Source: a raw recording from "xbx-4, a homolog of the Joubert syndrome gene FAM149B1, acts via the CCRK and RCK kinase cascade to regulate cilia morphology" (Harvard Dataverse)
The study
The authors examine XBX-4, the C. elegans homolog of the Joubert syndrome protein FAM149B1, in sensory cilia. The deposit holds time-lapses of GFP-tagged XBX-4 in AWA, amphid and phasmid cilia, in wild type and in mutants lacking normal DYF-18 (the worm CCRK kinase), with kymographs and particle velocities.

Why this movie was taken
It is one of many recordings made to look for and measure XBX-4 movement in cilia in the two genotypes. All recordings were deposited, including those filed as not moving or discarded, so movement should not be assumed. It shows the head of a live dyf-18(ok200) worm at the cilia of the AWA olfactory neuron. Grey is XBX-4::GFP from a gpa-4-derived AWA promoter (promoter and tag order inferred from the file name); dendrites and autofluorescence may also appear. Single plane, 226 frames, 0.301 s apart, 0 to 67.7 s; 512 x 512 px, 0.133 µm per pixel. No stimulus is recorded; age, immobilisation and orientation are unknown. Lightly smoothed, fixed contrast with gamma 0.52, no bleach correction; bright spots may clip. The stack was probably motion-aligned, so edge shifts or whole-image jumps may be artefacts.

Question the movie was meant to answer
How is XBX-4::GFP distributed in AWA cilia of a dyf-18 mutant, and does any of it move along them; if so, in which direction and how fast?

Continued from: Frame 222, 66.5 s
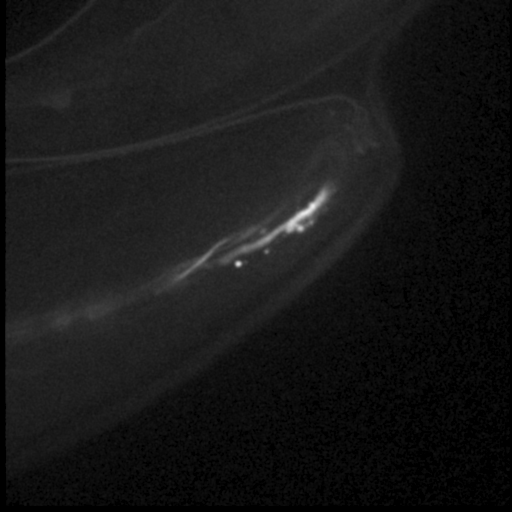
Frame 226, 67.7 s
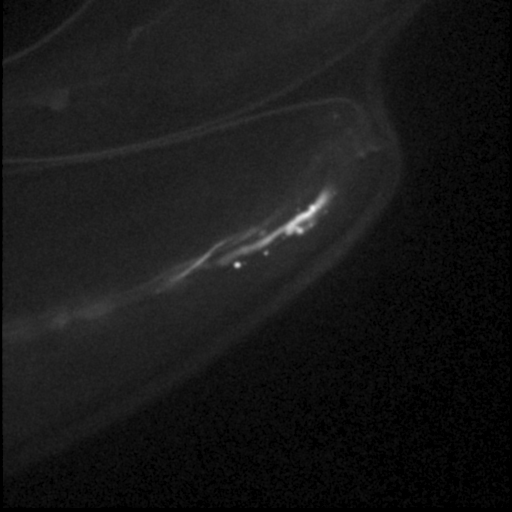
The AWA endings finish the recording with XBX-4 deposits in the same arrangement, while the front of the head makes another small swing. The bright front shifts by about 0.4 µm and the rear swelling, flanking puncta and main isolated punctum by about 0.2 to 0.3 µm, so the ending has turned slightly rather than grown. A nose-tip spot sharpens as the arch fades again, which fits tilt through focus. As in the previous second, movement in the neighbouring process is too weak to read here.

Over 67.7 s, XBX-4 shows two behaviours. Most of it sits in the lumpy, probably ciliary stretch and nearby puncta and does not travel, although weak trains could be hidden there. In the neighbouring process, faint particles run repeatedly away from the nose at about 1.3 µm/s, and none was seen returning. Whether that is traffic toward the cell body or toward the tip of a bent-back cilium depends on the identity of that process. Without wild type in this recording, neither behaviour can be attributed to loss of DYF-18.

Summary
AWA neurons sense attractive odours through cilia at the ends of their dendrites. In worm cilia generally, kinesin-2 and dynein carry IFT trains along the axoneme, typically at about 1 µm/s, while other proteins stay tethered or diffuse. Loss of DYF-18 lengthens worm cilia in other work (PMC9391949); here it is defective.

From 0.0 s, XBX-4 was concentrated in a probably ciliary stretch of roughly 8 µm, with weaker signal in two processes and small puncta alongside. These deposits kept their arrangement to 67.7 s. In the neighbouring process, faint particles ran rearward, away from the nose, repeatedly until about 65 s. The front of the head repeatedly flexed, for example outward by 15.3 s and back and forth between 22.6 and 38.5 s, without measurable ciliary growth. The front of the strong stretch slowly brightened as the isolated puncta and the process behind it faded; near 57 s the view swung back toward the opening one, with a filled, lobed connection. Creeping and shifting focus explains this better than protein redistribution.

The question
The movie largely answers this. XBX-4 is strongest in the lumpy, probably ciliary stretch and weaker in the processes behind and beside it; without a base marker, the ciliary boundary is uncertain. The conspicuous deposits do not travel: the two isolated puncta stay about 4 µm apart and drift together by about 0.6 µm or less.

Some XBX-4 does move. About 22 faint particles, most only a tenth or so brighter than their surroundings, pass along up to roughly 10 µm of the neighbouring process, all away from the nose, at about 1.3 µm/s (roughly 0.9 toward the rear, up to 1.5 in front). The clearest run at about 0 to 5, 36 to 41, 46 and 55 s. No forward stream was found, and lines beside the process show no such movement. No reliable trains were found in the strong stretch or the process behind it, where near-saturation and focal changes could hide them. If the neighbouring process is a dendrite, the movement is toward the cell body; if it is a cilium bent back through the arch at the nose, it is toward the tip. One mutant recording cannot show whether losing DYF-18 causes any of this.

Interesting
The one-way traffic may run in a bent-back cilium. The faint arch ahead of the endings, clearest near 38.5 and 55.4 s, has one limb toward the strong front and one toward the neighbouring process, and another mutant recording (AWA-dyf-18_004) shows strong one-way movement along a recurved ending. Retrograde traffic in an AWA dendrite, reported for the receptor ODR-10 (PMC11593760), is the main alternative. I am confident of the direction and speed, not of the process's identity. A transition-zone marker with an AWA membrane marker in z-stacks would decide.

Small XBX-4 puncta persist beside the ending, including two isolated ones visible from 0.0 to 67.7 s. They could be ciliary material taken up by sheath glia, as shown for membrane proteins of AWA and other amphid neurons (PMC8492061), or branch tips or autofluorescent granules. Their persistence is certain, their origin is not. A glial membrane marker and non-transgenic controls would separate these.

The strong ending has lobes along one side, visible at 0.0 s and clearest from 57.8 to 67.7 s. They could be short branches, as grow from the AWA cilium base when IFT is blocked for long (PMC11593760), or membrane folds. Confidence is moderate for the lobes and low for any mutant defect. Z-stacks of membrane-labelled AWA in wild type and mutant, scored blind, would test it.

